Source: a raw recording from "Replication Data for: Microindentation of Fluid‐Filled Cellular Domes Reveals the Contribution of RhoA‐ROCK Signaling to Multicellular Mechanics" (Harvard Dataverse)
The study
The authors use cell monolayers that form fluid-filled domes (places where the layer lifts off the dish), and indent the domes with a micro-tensiometer to study RhoA-ROCK signalling in multicellular mechanics. Cell type and species are not stated; a lab sheet suggests iPSC-derived choroid-plexus-like epithelium (inferred).

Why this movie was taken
It belongs to a 4 kDa dextran permeability assay in which nine fields were each recorded twice at '0hr' and twice at '2hr' of Rho activation, with no untreated time-matched control. This is field 9, third of four recordings, labelled '2hr' (Rho Activator II, inferred; dose unknown), begun 160 min after the first baseline began. Top view, one confocal plane; a second plane 30 µm away and a very weak 561 nm channel are omitted. Grey is 488 nm-excited fluorescence, inferred to be dextran; darker then means less dye in the optical section. There is no cell label, domes are not annotated, and bright specks are unidentified. Seven frames, 86 s apart, 0 to 518 s; field 3.1 mm wide, 3.04 µm/pixel. Times of dextran and drug addition are not recorded; no stimulus is recorded during filming. Contrast is fixed within the movie, with the brightest specks clipped; brightness cannot be compared between movies.

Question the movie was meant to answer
Does the distribution of dextran fluorescence across the monolayer change over about 9 min at nominal 2 h of Rho activation, and if so, where?

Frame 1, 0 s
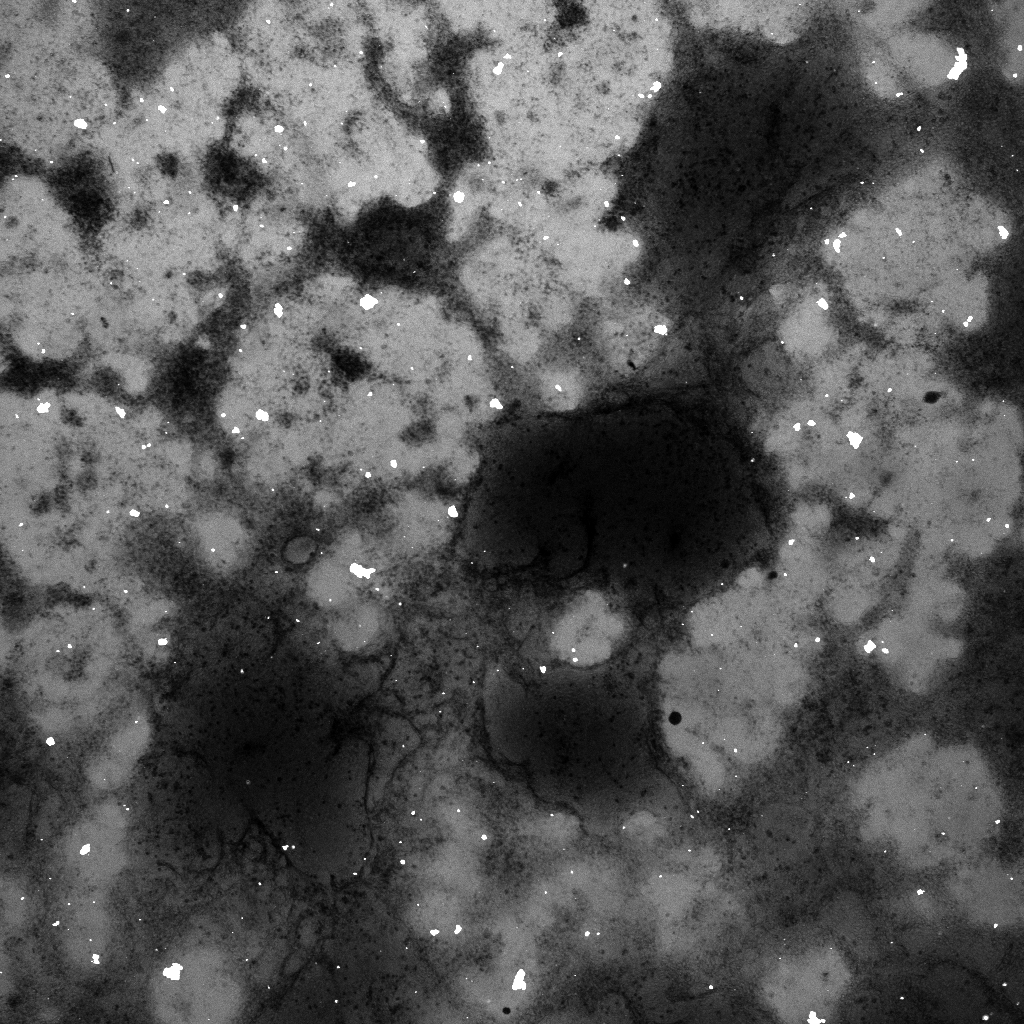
The system is an epithelial monolayer, probably choroid-plexus-like, acting as a barrier. In dome-forming epithelia such as MDCK, tight junctions seal the gaps between cells while fluid pumped from the apical to the basal side collects beneath the layer and lifts it (PMC10690596); whether these cells pump the same way is not known, since choroid plexus normally secretes toward its apical side. RhoA, through ROCK, drives myosin II contraction. In intestinal epithelium, its activation contracts the junctional actin belt and can make tight junctions leakier (PMC7278945). The 4 kDa dextran, small enough to slip through leaky junctions, tests whether that has happened here after nominally 2 h of activation.

At this moment dye is very unevenly distributed across the layer. Lobed areas hold abundant dextran, peppered with small dark spots that are probably cells or cell parts excluding it. Between them lie dye-poor areas, the darkest nearly 1 mm wide and studded with similar spots, so cells probably continue across it. These are plausibly domes that displace or exclude dextran, and the dark, branching lines at their margins and across them could be folds or crowded cells. The darkest area and a smaller neighbour grade from dimmer centres to brighter edges, which could mean dye entering from the rim, but a curved dome cut by one optical plane, or thick tissue blocking light, would look similar. One frame cannot separate slow leakage from a stable barrier; filling of the dark areas over time would favour leakage, although a subsiding dome would brighten too.

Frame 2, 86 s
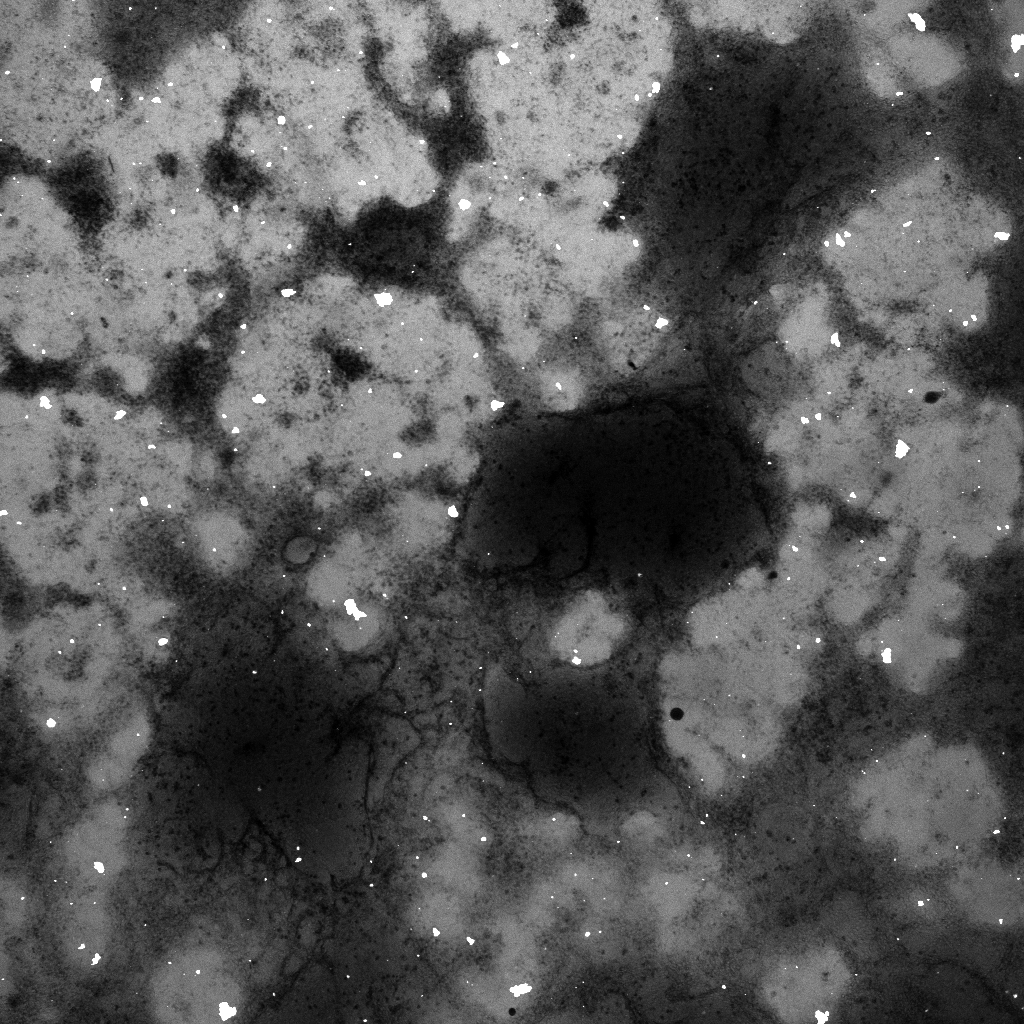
The barrier pattern held over this 86 s. The large dark areas did not visibly fill, their gradients look the same, and the dye-rich lobes and branching dark lines kept their outlines, so neither dome collapse nor fast leakage is under way.

That steadiness is informative: in water, 4 kDa dextran typically spreads 100-200 µm in this time. If dye-rich and dye-poor fluid met freely, their edges should have blurred, so cells probably separate them, or tissue simply displaces or hides the dye. A true inward gradient in the smaller dark area should soften within several minutes, whereas one caused by dome curvature or shading should persist.

Only the bright specks moved clearly. Several large ones shifted roughly 50-150 µm in different directions while others stayed put, which rules out stage drift. They are probably loose aggregates carried by slow flow in the medium. One passed between adjoining dye-rich lobes, consistent with those lobes sharing open fluid, unless it floats above the focal plane.

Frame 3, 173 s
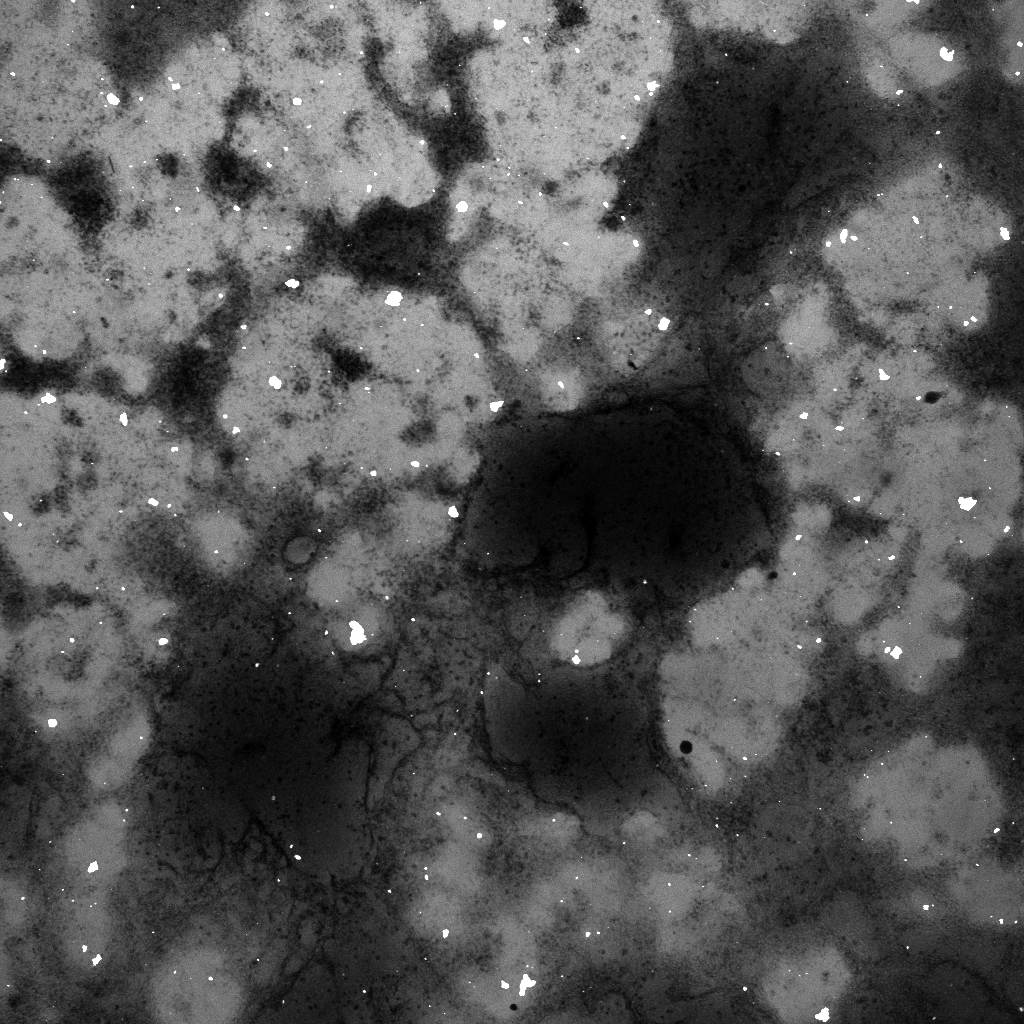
The layer keeps its overall barrier pattern, with dye-rich lobes holding their edges, but one region is beginning to change. In the broad dark area crossed by branching folds, the dimmest part is about 4% brighter than at the start relative to the lobes, while the tissue between it and the smaller dark area is about 4% dimmer. Dye leaking inward should not darken a neighbour, so a slow change in tissue height, such as a dome changing shape, is a better guess. The smaller dark area's dim centre and brighter rim have changed by only about 1% over 173 s, in which free 4 kDa dextran would typically spread about 200 µm; that weighs against dye diffusing freely inward and favours dome curvature or shading.

In the dye-rich lobe beside that smaller area, a round, dye-excluding body about 40 µm across drifted roughly 100 µm toward the lobe's tapered end. It is probably a shed cell cluster or a bubble, and its crisp outline suggests it displaces dye within or near the optical section. Elsewhere an aggregate travelled about 180 µm (2.1 µm/s) out of one lobe, over the darker strip beside it and into the next, so loose material can pass above at least some of these boundaries. Other aggregates at lobe margins stayed put, probably stuck to cells.

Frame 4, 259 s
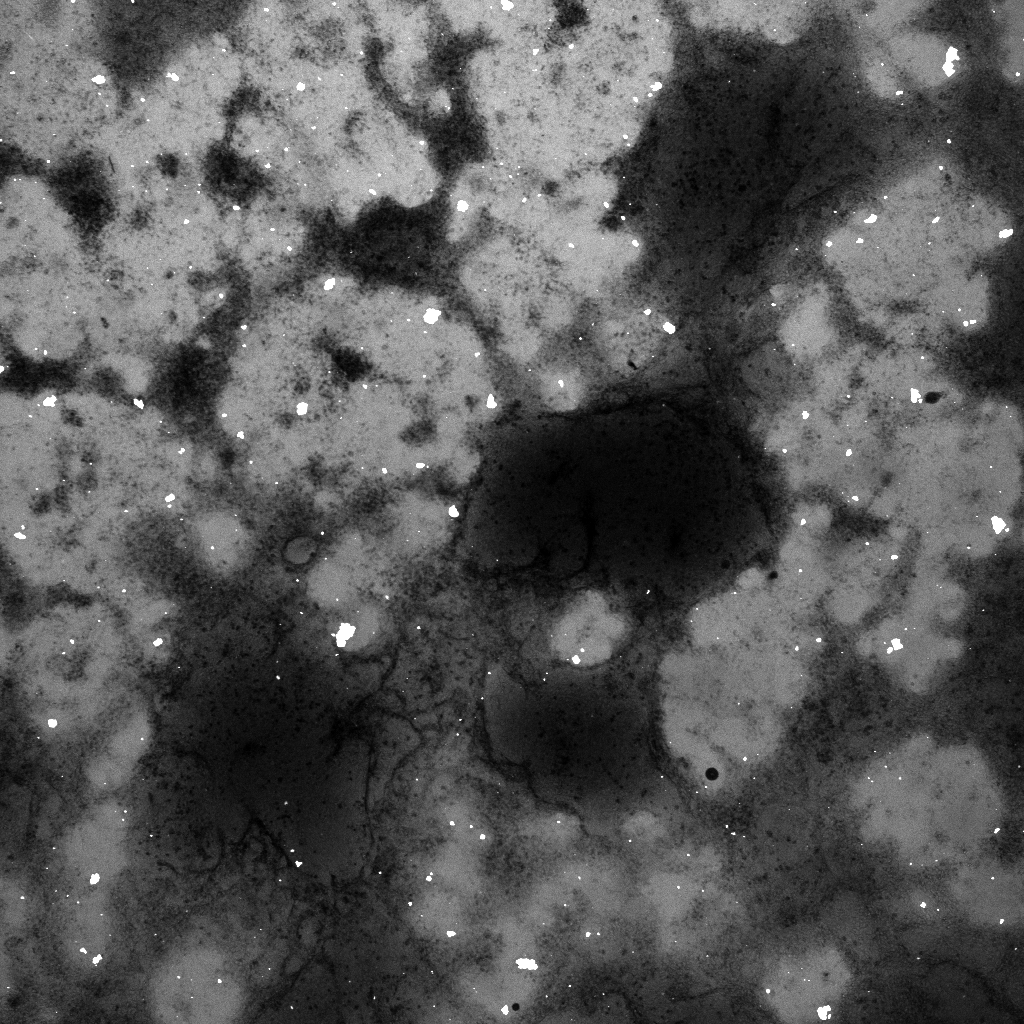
The monolayer still keeps its dye-rich and dye-poor regions apart after more than four minutes, while the slow local change continues. In the broad folded dark area the dimmest part is now about 7% brighter than at the start, relative to the lobes, and its flank toward the smaller dark area is about 6% dimmer. Opposite changes side by side fit tissue sinking in one place and rising in another better than dye simply leaking in, though the height of the layer is not measured. The smaller dark area keeps its dim centre, again favouring dome curvature or shading over dye diffusing freely inward.

The fluid shows some shared movement. Three large aggregates in separate dye-rich lobes, and the round dye-excluding body, travelled roughly 110-125 µm on nearly parallel paths, at about 1.3 µm/s. Others took different paths or stayed put, probably stuck to cells. This suggests slow currents in the medium over the lobes, perhaps thermal convection, rather than cells crawling or the layer contracting, since the tissue outlines did not move sideways. The body is now close to the tapered end of its lobe; if it stops or turns there, that would favour a physical wall, whereas crossing would suggest it floats above.

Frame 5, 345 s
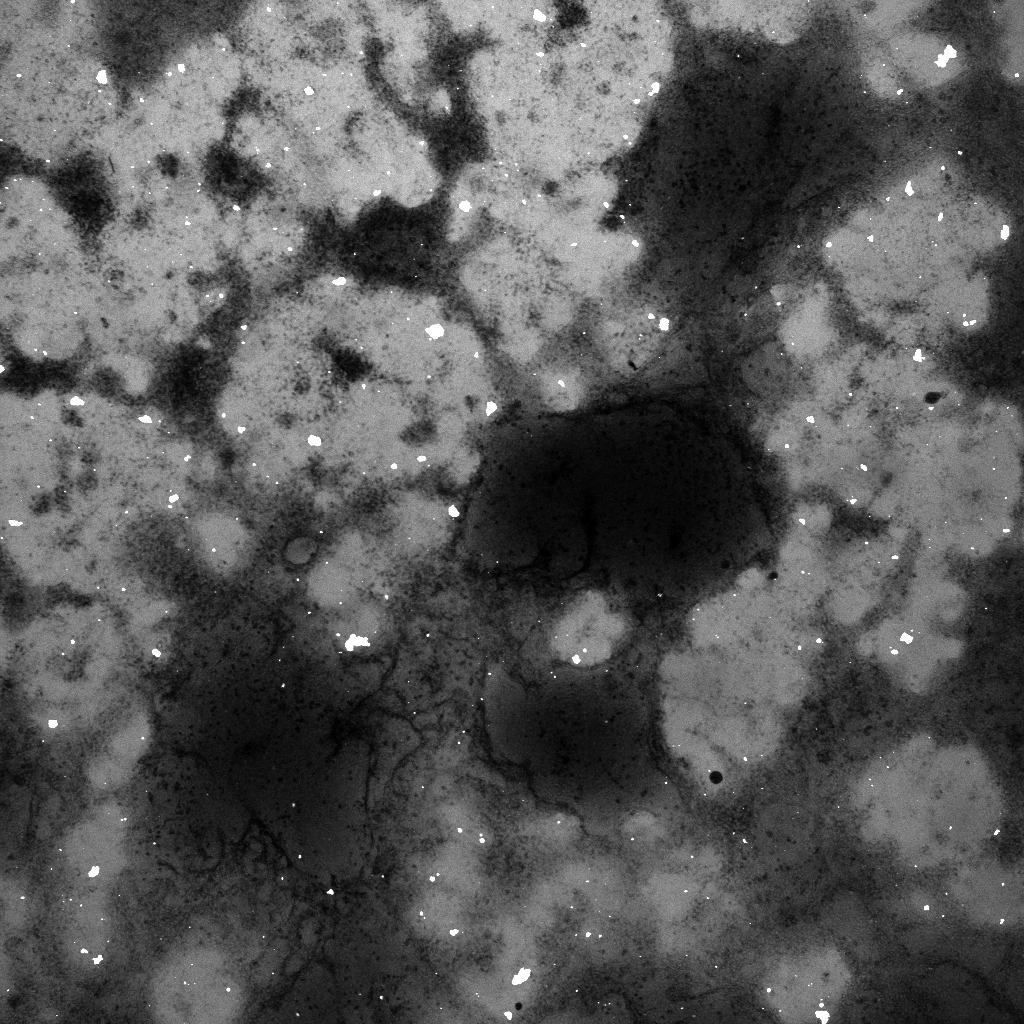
The barrier pattern persists at large scale for nearly six minutes, and the smaller dark area's dim centre has not softened. That again favours dome curvature or shading there over free inward diffusion, though slow leakage through tight junctions would still escape notice. The broad folded dark area keeps changing steadily: its dimmest part is about 9% brighter than at the start and its flank about 7% dimmer, relative to the lobes. The branching folds hardly moved sideways, so no strong in-plane contraction shows; a slow change in tissue height remains the simplest guess.

The round dye-excluding body nearly stopped near its lobe's tapered end, moving only about 15 µm after more than 100 µm in the previous interval. Contact with a cell wall, or sticking to it, would explain this and fits a fluid-filled lobe with a physical edge. Flow also varied from place to place: in another lobe one large aggregate travelled about 100 µm while its neighbour covered about 45 µm, and elsewhere aggregates moved sideways or in the opposite direction. Weak, locally varying stirring fits this better than one current over the whole layer, and slack flow may also explain the body's halt.

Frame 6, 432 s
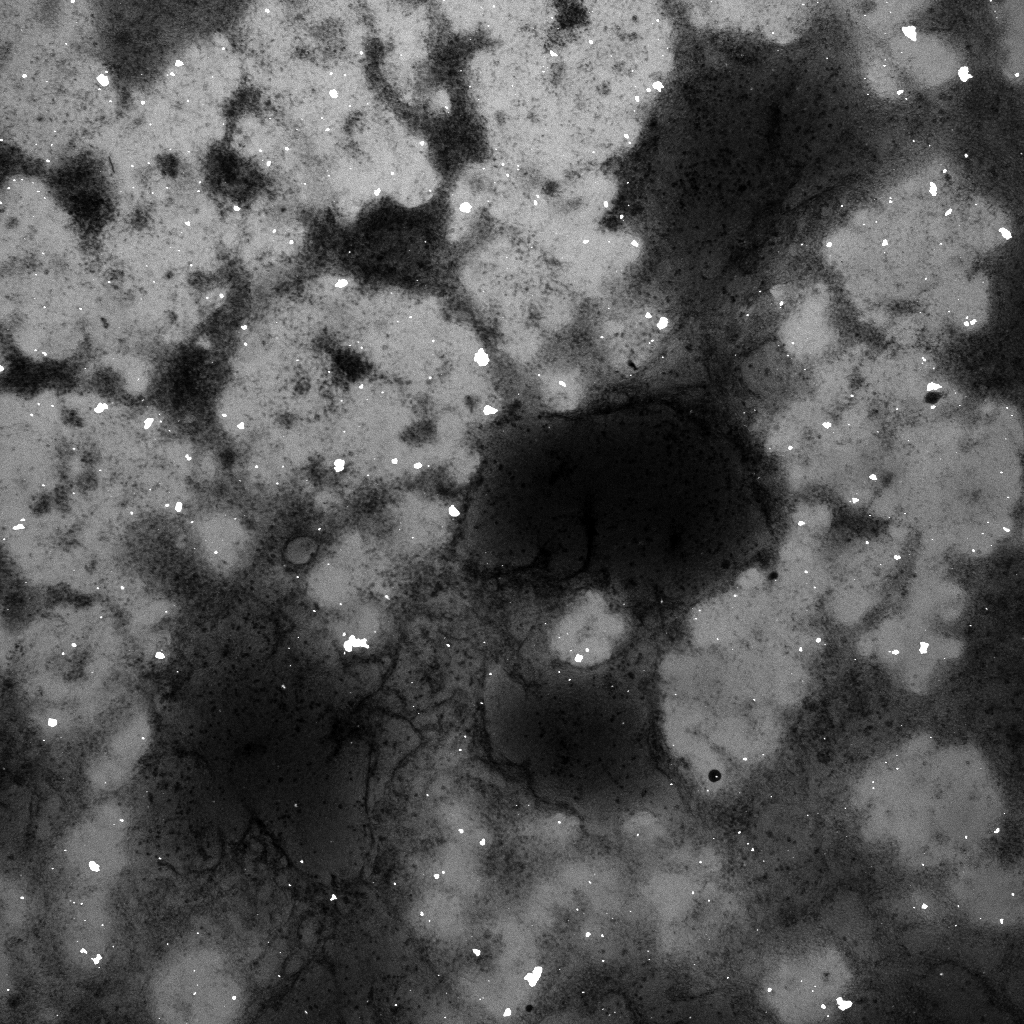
The layer still keeps dye-rich and dye-poor fluid apart after more than seven minutes. The smaller dark area's dim centre now gives a sharper test: free 4 kDa dextran would by now typically spread over 300 µm, more than that area's radius of roughly 250 µm, yet its gradient has not visibly softened. Dome curvature or shading is therefore the better explanation than dye diffusing freely inward, although slow leakage through tight junctions remains possible. In the broad folded dark area, the dimmest part has reached about 12% above its starting level, relative to the lobes, and its flank about 9% below. The steady, opposite drift suggests a slow mechanical adjustment, perhaps of fluid beneath the layer.

The fluid over the layer sped up locally. In the large round lobe, one aggregate travelled about 160 µm (1.9 µm/s) toward the margin while its neighbour went about 105 µm in a similar direction; aggregates at the lobe's edges stayed put, probably stuck to cells. The round dye-excluding body stayed near the tapered end of its own lobe, but that is about 1.5 mm away, so the faster flow does not test it. Adhesion, wall contact and slack flow all remain possible.

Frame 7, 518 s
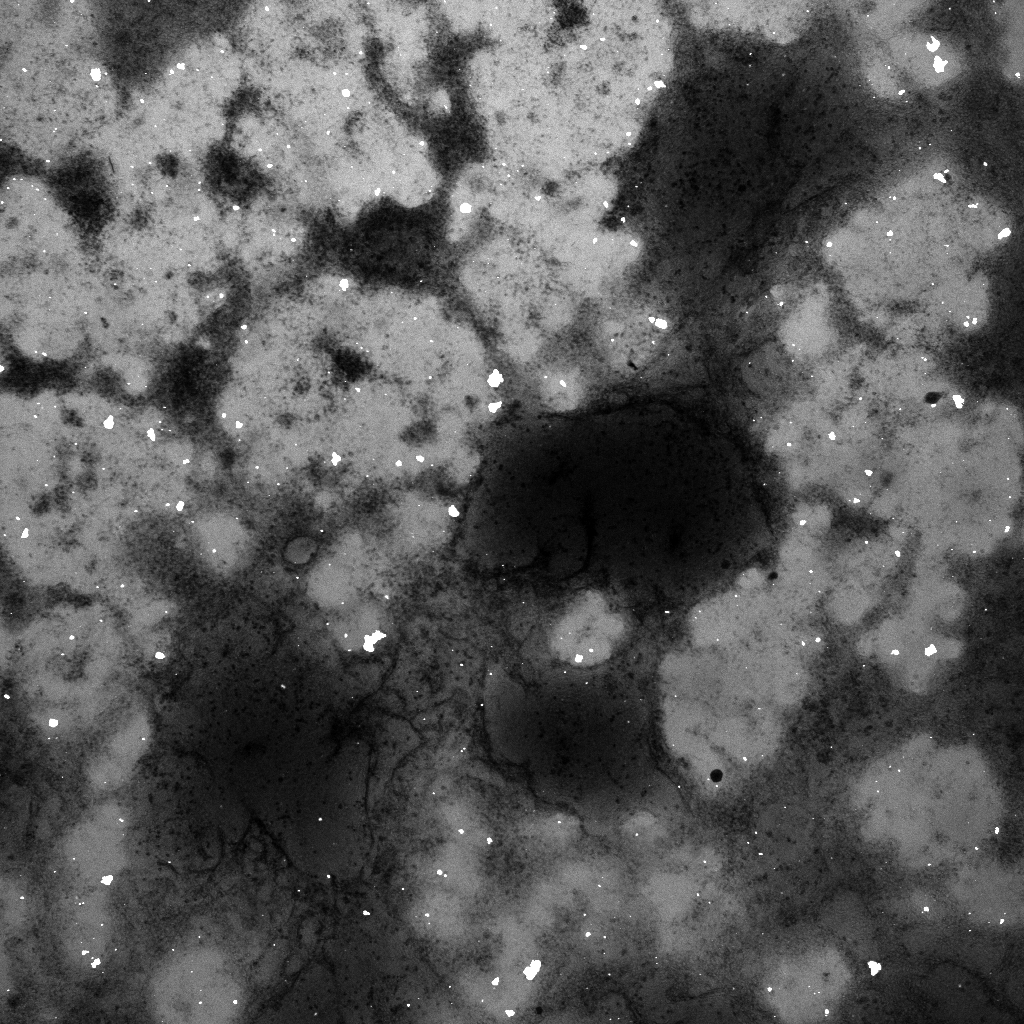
The layer ends the recording with its large dye-rich and dye-poor regions in place, but not wholly unchanged. Relative to the lobes, the dimmest part of the broad folded dark area is now about 14% brighter than at the start, while a band of tissue along its flank and another margin, roughly 0.25 mm² in all, is about 10% dimmer. The opposite signs favour a slow change in tissue height, such as a dome subsiding or shifting, over simple filling with dye, but neither height nor leakage is measured. Elsewhere the dark areas brightened by only a few percent, the smaller one keeps its dim centre, and the folds hold their positions, so no rapid leakage, dome collapse or strong contraction is visible. This does not prove tight junctions are intact, and without an untreated control the change cannot be tied to RhoA.

The medium kept stirring unevenly. In the large round lobe, an aggregate that had stayed at the margin shifted only about 19 µm while its drifting neighbour came on about 75 µm, halving the gap between them; another, well inside the lobe, also nearly halted. The dye-excluding body stayed near the tapered end of its lobe. Lobe edges, adhesion and slack flow could each contribute. A clump elsewhere turned and moved about 55 µm, and another went about 140 µm in a different direction, so local stirring fits better than a single current.

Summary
The system is an epithelial monolayer, probably choroid-plexus-like, whose tight junctions and ion transport can trap fluid beneath it as domes. In other epithelia, RhoA acting through ROCK drives myosin II contraction, which can strain those junctions, and leaking dextran would report such a failure.

From 0 to 518 s the layer held its main pattern. Lobes rich in dextran surrounded dye-poor areas, plausibly domes, although other tissue that displaces or hides dye could look similar. No dome visibly collapsed, and the branching dark lines, possibly folds, kept their positions. One region changed slowly: relative to the lobes, the dimmest part of the broad folded dark area brightened by about 14%, while tissue along its flank dimmed by about 10%.

The fluid's contents moved much faster. Bright aggregates, probably loose in the medium, drifted at up to about 2.1 µm/s in locally varying directions. A dye-excluding body, probably a cell cluster or bubble, travelled to its lobe's tapered end by 259 s and stayed nearby until 518 s.

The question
The large-scale dextran distribution did not change in about 9 min at nominal 2 h, but it did change locally, in and beside the broad folded dark area, steadily and in opposite directions. The other large dark areas brightened by only a few percent relative to the lobes, as dark areas in two baseline fields also did. The movie answers the question for changes within this recording, but only partly for permeability: exchange outside this plane, very slow filling, or leakage completed before filming would escape notice. Two baseline fields showed no comparable sustained, paired brightening and dimming, but these are different fields, without an untreated time-matched control. The pattern shows neither an intact barrier nor an effect, or lack of effect, of RhoA.

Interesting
First, the broad folded dark area brightened in its core while its flank dimmed. Leakage alone should not darken a neighbour, so the layer may be slowly changing height as fluid shifts beneath it (moderate confidence). In another field of this assay, a large dark area present at baseline was gone at nominal 2 h, consistent with domes that can subside. Repeated z-stacks with a membrane label would test this.

Second, the smaller dark area kept a dim centre and brighter rim throughout. Because free dextran should soften such a gradient in this time, dome curvature or shading is likelier (moderate confidence); baseline fields show similar dim centres. Photobleaching inside it would separate shape from dye exchange.

Third, the dye-excluding body stopped near a lobe's end, yet an aggregate crossed from one lobe over a darker strip into the next, and another nearly halted well inside a lobe. Lobes may be fluid wells that shed material can float over (low confidence). Inert beads tracked in three dimensions alongside labelled cells would test this.

Fourth, a dark-rimmed oval about 100 µm long, beside the central dark area, stayed fixed with an interior brighter than its rim. It could be a small cyst or dome containing dextran, or a fold or debris (low confidence). Staining for ZO-1 and nuclei would show whether cells seal it.

